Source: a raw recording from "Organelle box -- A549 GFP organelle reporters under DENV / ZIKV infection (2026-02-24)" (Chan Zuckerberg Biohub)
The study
Live A549 human lung adenocarcinoma cells, each well carrying one GFP-tagged organelle marker, are imaged in 3D every 6 h on a spinning-disk confocal, in two uninfected replicate wells, a dengue-virus well and a Zika-virus well. The collection allows organelle markers and cell appearance to be compared across these conditions.

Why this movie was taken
It is one of nine RAB11A fields from dengue well C5; nobody chose it for what it shows. Left: GFP-tagged RAB11A, a marker for recycling endosomes, as a maximum projection that may not span the cells' whole depth, shown with gamma 0.7; the brightest parts can saturate. Right: label-free phase of the same field, one plane, reconstructed from brightfield. Virus was added a few hours before filming; exact time and dose are not given. No channel reports which cells are infected. There are only 4 frames, at 0, 6, 12 and 18 h after the first, so cells can move, divide or detach unseen. Scale 0.352 µm per pixel. Contrast is fixed across this marker's movies; bleaching, drift and focus are uncorrected. Fields of one well may overlap and are not independent replicates.

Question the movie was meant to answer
Do the RAB11A signal and the cells' appearance in phase change over 18 h in the dengue well, and if so how, compared with the uninfected and Zika wells?

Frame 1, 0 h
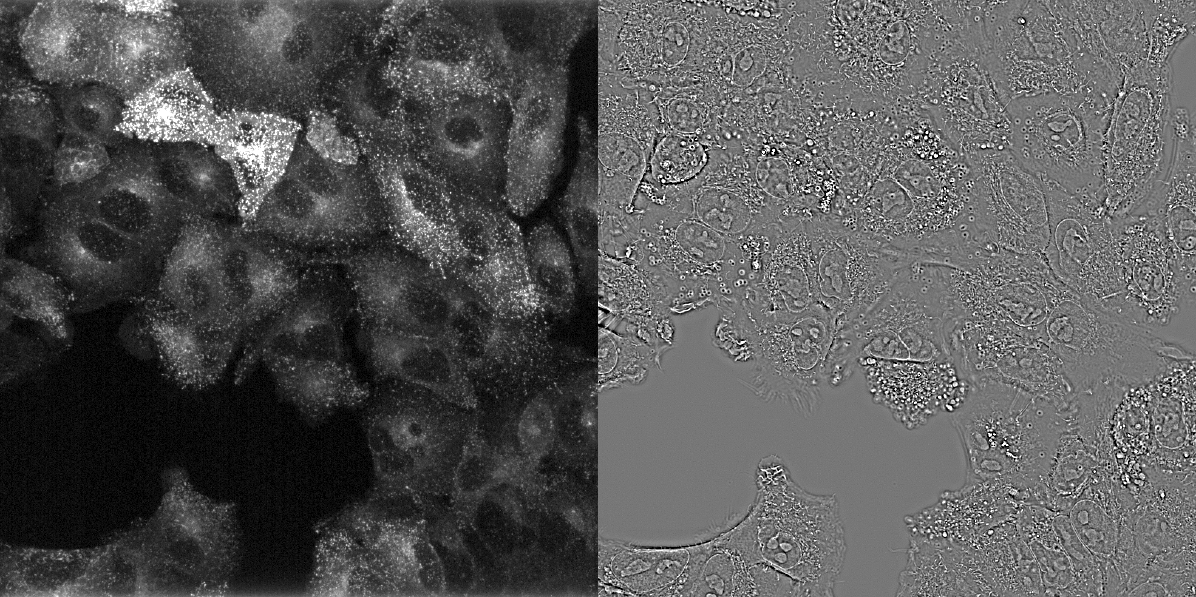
These A549 lung epithelial cells are running their recycling pathway: RAB11A, a small GTPase, marks the endosomes that return internalised receptors and membrane to the cell surface. In other cells these carriers gather near the centrosome and travel along microtubules, with motors recruited by RAB11 effectors. Here, many cells show that layout, with a hazy RAB11A concentration beside a dark nucleus and fine puncta scattered outward, some reaching the cell edges. The diffuse signal probably combines cytosolic RAB11A with vesicles too small to resolve.

RAB11A level differs greatly between neighbours. Two adjoining cells are packed with bright puncta, partly saturated, which most simply reflects higher tagged-protein expression and cannot identify infection.

Dengue enters by endocytosis, replicates on ER membranes and leaves through the secretory route, so the experiment asks whether infection eventually disturbs recycling or cell health. At this first time point, a few hours after virus addition, the population looks largely intact: most cells are spread and adherent, with clear nuclei and nucleoli, around a cell-free gap. Some cells, including one at the gap margin, hold many refractile granules, possibly lipid droplets or vacuoles. With no earlier frame, these cannot be attributed to dengue.

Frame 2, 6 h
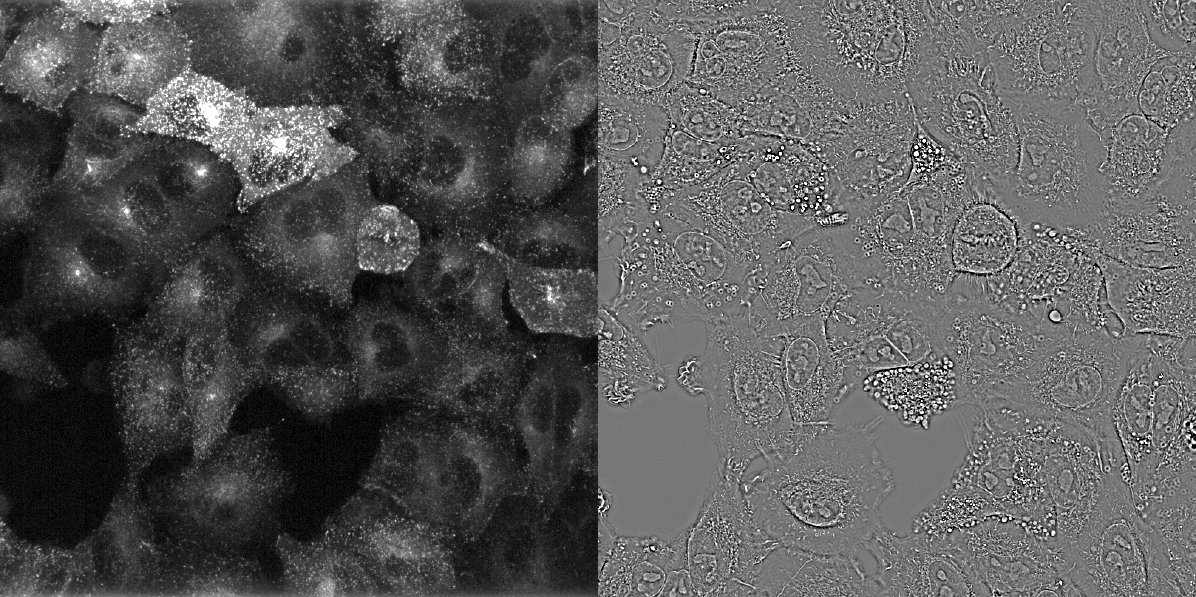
The population is still dividing and migrating, so any dengue infection has not caused general collapse by 6 h. One cell has rounded up in mitosis: phase shows a chromosome plate across its middle, consistent with metaphase, and fine fibres that probably keep it anchored. Its RAB11A puncta lie throughout the cytoplasm and along the cortex, with a few brighter clusters near the plate. In other dividing cells, RAB11 endosomes reorganise around the spindle and later supply membrane for cytokinesis.

Several dim interphase cells now hold RAB11A in tighter, brighter spots beside their nuclei, while fine puncta remain dispersed. Two of these spots already existed faintly at 0 h; a third cell has replaced a broad perinuclear arc with one spot. The high-expressing pair keeps its juxtanuclear pools without clear tightening, although saturation limits that reading. Recycling endosomes have probably gathered nearer the centrosome, through altered microtubule transport or cell-cycle stage. Spots also sharpen over this interval in fields of the uninfected wells, so infection is not needed to explain it.

Spread cells now divide the cell-free gap, one bearing thin protrusions, as expected of migration into open space. The granule-filled cell at its margin persists, without evidence that its granules reflect infection.

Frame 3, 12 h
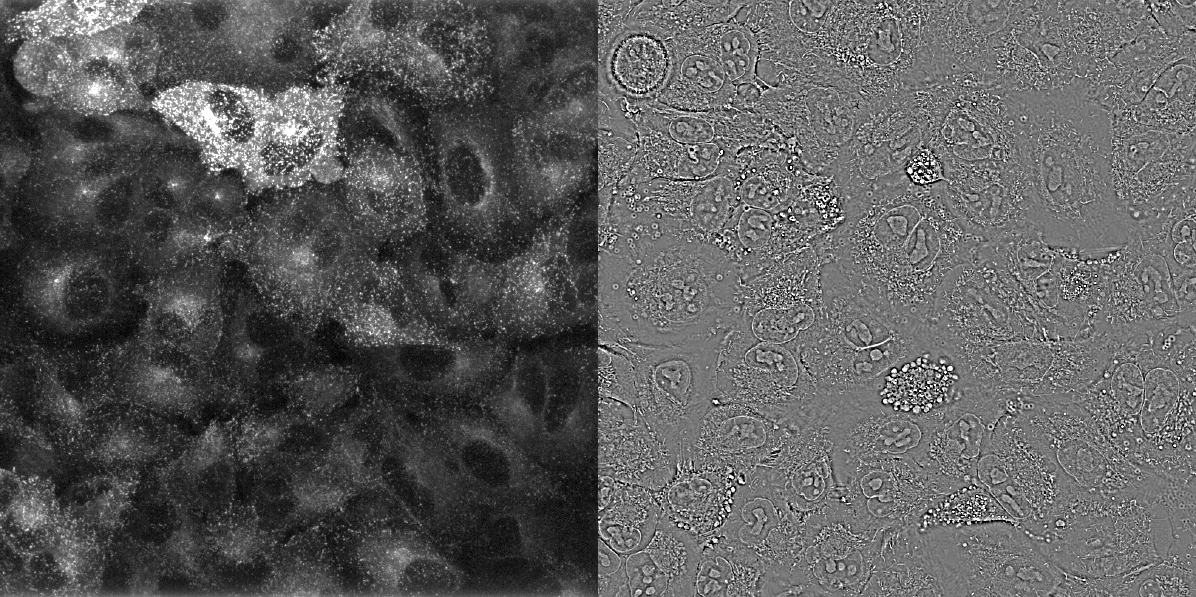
The monolayer has closed over its open space: cells have spread and migrated into the gap, perhaps helped by division, so dim cytoplasm and RAB11A puncta now cover almost all the ground that was empty at 6 h. This needs working adhesion, motility and membrane supply, arguing against widespread dengue damage so far, though not against infection.

The metaphase cell is no longer rounded; it has probably divided and respread, but its daughters cannot be traced. Another cell, near the upper left, has rounded up, most likely for mitosis, although no clear chromosome plate confirms this.

RAB11A has not kept tightening around nuclei. Some cells retain compact spots, many show a broader juxtanuclear haze, and the high-expressing pair still holds both clusters and abundant puncta. The 6 h compaction therefore looks variable between cells rather than progressive.

One granule-filled cell persists, now enclosed by neighbours, while a smaller one has retracted into a compact body, possibly stressed or dying; neither change identifies infection.

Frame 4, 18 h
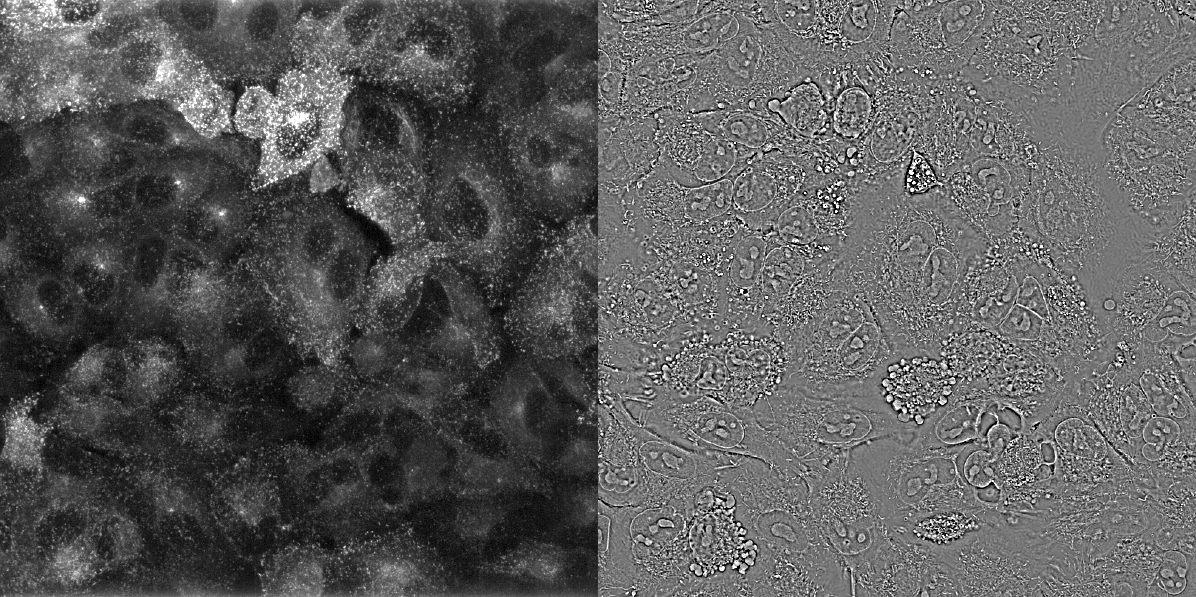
The culture stays largely alive and adherent, but a new kind of damage or engulfment appears in one spot. In the lower half, several clear, sharply bounded spaces about 4–8 µm across now surround a granular cell body and press against rounded or indented nuclei; they are dimmer for RAB11A than the granular cytoplasm. They could be swollen vacuoles, cell-in-cell engulfment or fluid trapped between overlapping cells. Zika virus can cause ER-derived vacuolation (PMC6971992), but nothing here shows that dengue caused these.

Where the left-hand high RAB11A expresser lay at 12 h, two compact, puncta-filled cells now face each other across a narrow cleft. They are probably new daughters of that cell, having rounded outlines and similar RAB11A brightness, though the division went unseen, no clear nucleus is resolved in either, and retraction or crowding is possible. The rounded cell near the upper left is gone, having respread, moved or detached.

RAB11A shows no shared shift. Three dim cells keep single tight juxtanuclear spots within about 2–6 µm of their 12 h places, beside nuclei in matching positions, one now brighter, suggesting a lasting pericentrosomal recycling compartment. Other cells keep a broad haze and scattered puncta.

Granule-rich cells are more conspicuous, and the persistent one has larger bodies at its rim. Local stress or lipid storage is possible; infection, crowding and culture age remain candidates.

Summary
RAB11A is a small GTPase on recycling endosomes, which return internalised receptors and membrane to the cell surface. In these A549 cells it marks juxtanuclear pools, probably near the centrosome, and scattered puncta. Its level differs strongly between neighbours throughout.

At 0 h, mostly spread cells bordered a gap of about 15% of the field. By 6 h the gap had halved, one cell was in apparent metaphase with RAB11A puncta through its cytoplasm and along its cortex, and several dim interphase cells had tighter juxtanuclear spots. By 12 h, migration and spreading, perhaps helped by division, had closed the gap. Compact spots persisted in some cells, while others had broader haze. At 18 h, most cells remained adherent, and two compact high expressers faced each other, probably daughters of an unseen division. Granule-rich cells were more conspicuous, and clear vacuole-like spaces surrounded one granular cell body. The cells thus kept dividing, moving and maintaining recycling compartments, with local signs of stress, storage or engulfment.

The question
RAB11A shows no dengue-specific change in the fields compared: this one, a second dengue field, two uninfected fields from separate wells, and two from the Zika well. Here the frame's mean RAB11A signal rises about 20% as cells fill the gap; per cell-covered area it stays within about 10%. Tight juxtanuclear spots appear and fade in every condition, including a similar 0–6 h rise in one uninfected field.

Phase changes more, but mostly not uniquely. Gaps shrink in all six fields. Strongly granular area rises from about 2% to 4% here, and from 1% to 4% in one uninfected field, while the other stays below 1%; the highest final value, 8%, is in a Zika field. Clear spaces around granular or lobed cells at 18 h appear here and in both Zika fields, but not clearly in either uninfected field or as prominently in the other dengue field. That is a lead, not a result: there are few fields, one dengue well and one Zika well, and no infection marker.

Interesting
1. Several clear spaces, each about 4–8 µm across, surround one granular cell body at 18 h, absent there at 12 h, with indented nuclei and little RAB11A. Swollen vacuoles, entosis or trapped fluid could explain them. Zika virus causes ER-derived vacuolation (PMC6971992); in entosis a large vacuole surrounds the inner cell and the host nucleus is crescent-shaped (PMC10907354). I am confident they exist, unsure what they are. ER and membrane dyes, viral antigen staining and frequent 3D imaging would distinguish these.

2. One granule-packed cell stays in nearly the same place from 0 to 18 h and shows no clear nucleus, while RAB11A puncta remain over it. It may be lipid-laden, senescent or dying. Similar cells occur in uninfected wells, so the state need not be viral. Lipid and viability dyes would test this.

3. Closely paired nuclei have at least two origins. One pair at 0 h, with separate RAB11A pools on opposite sides, is apart by 6 h, as expected of neighbouring cells or new daughters. Another pair stays together with one shared pool from 0 to 18 h and is probably binucleate. Paired nuclei also occur in uninfected fields. Membrane labelling and frequent imaging would confirm this.

4. Three tight RAB11A spots at 18 h lie within about 2–6 µm of their 12 h places. They may be lasting pericentrosomal compartments (moderate confidence). Pericentrin staining, brief nocodazole treatment and frequent imaging would test this.

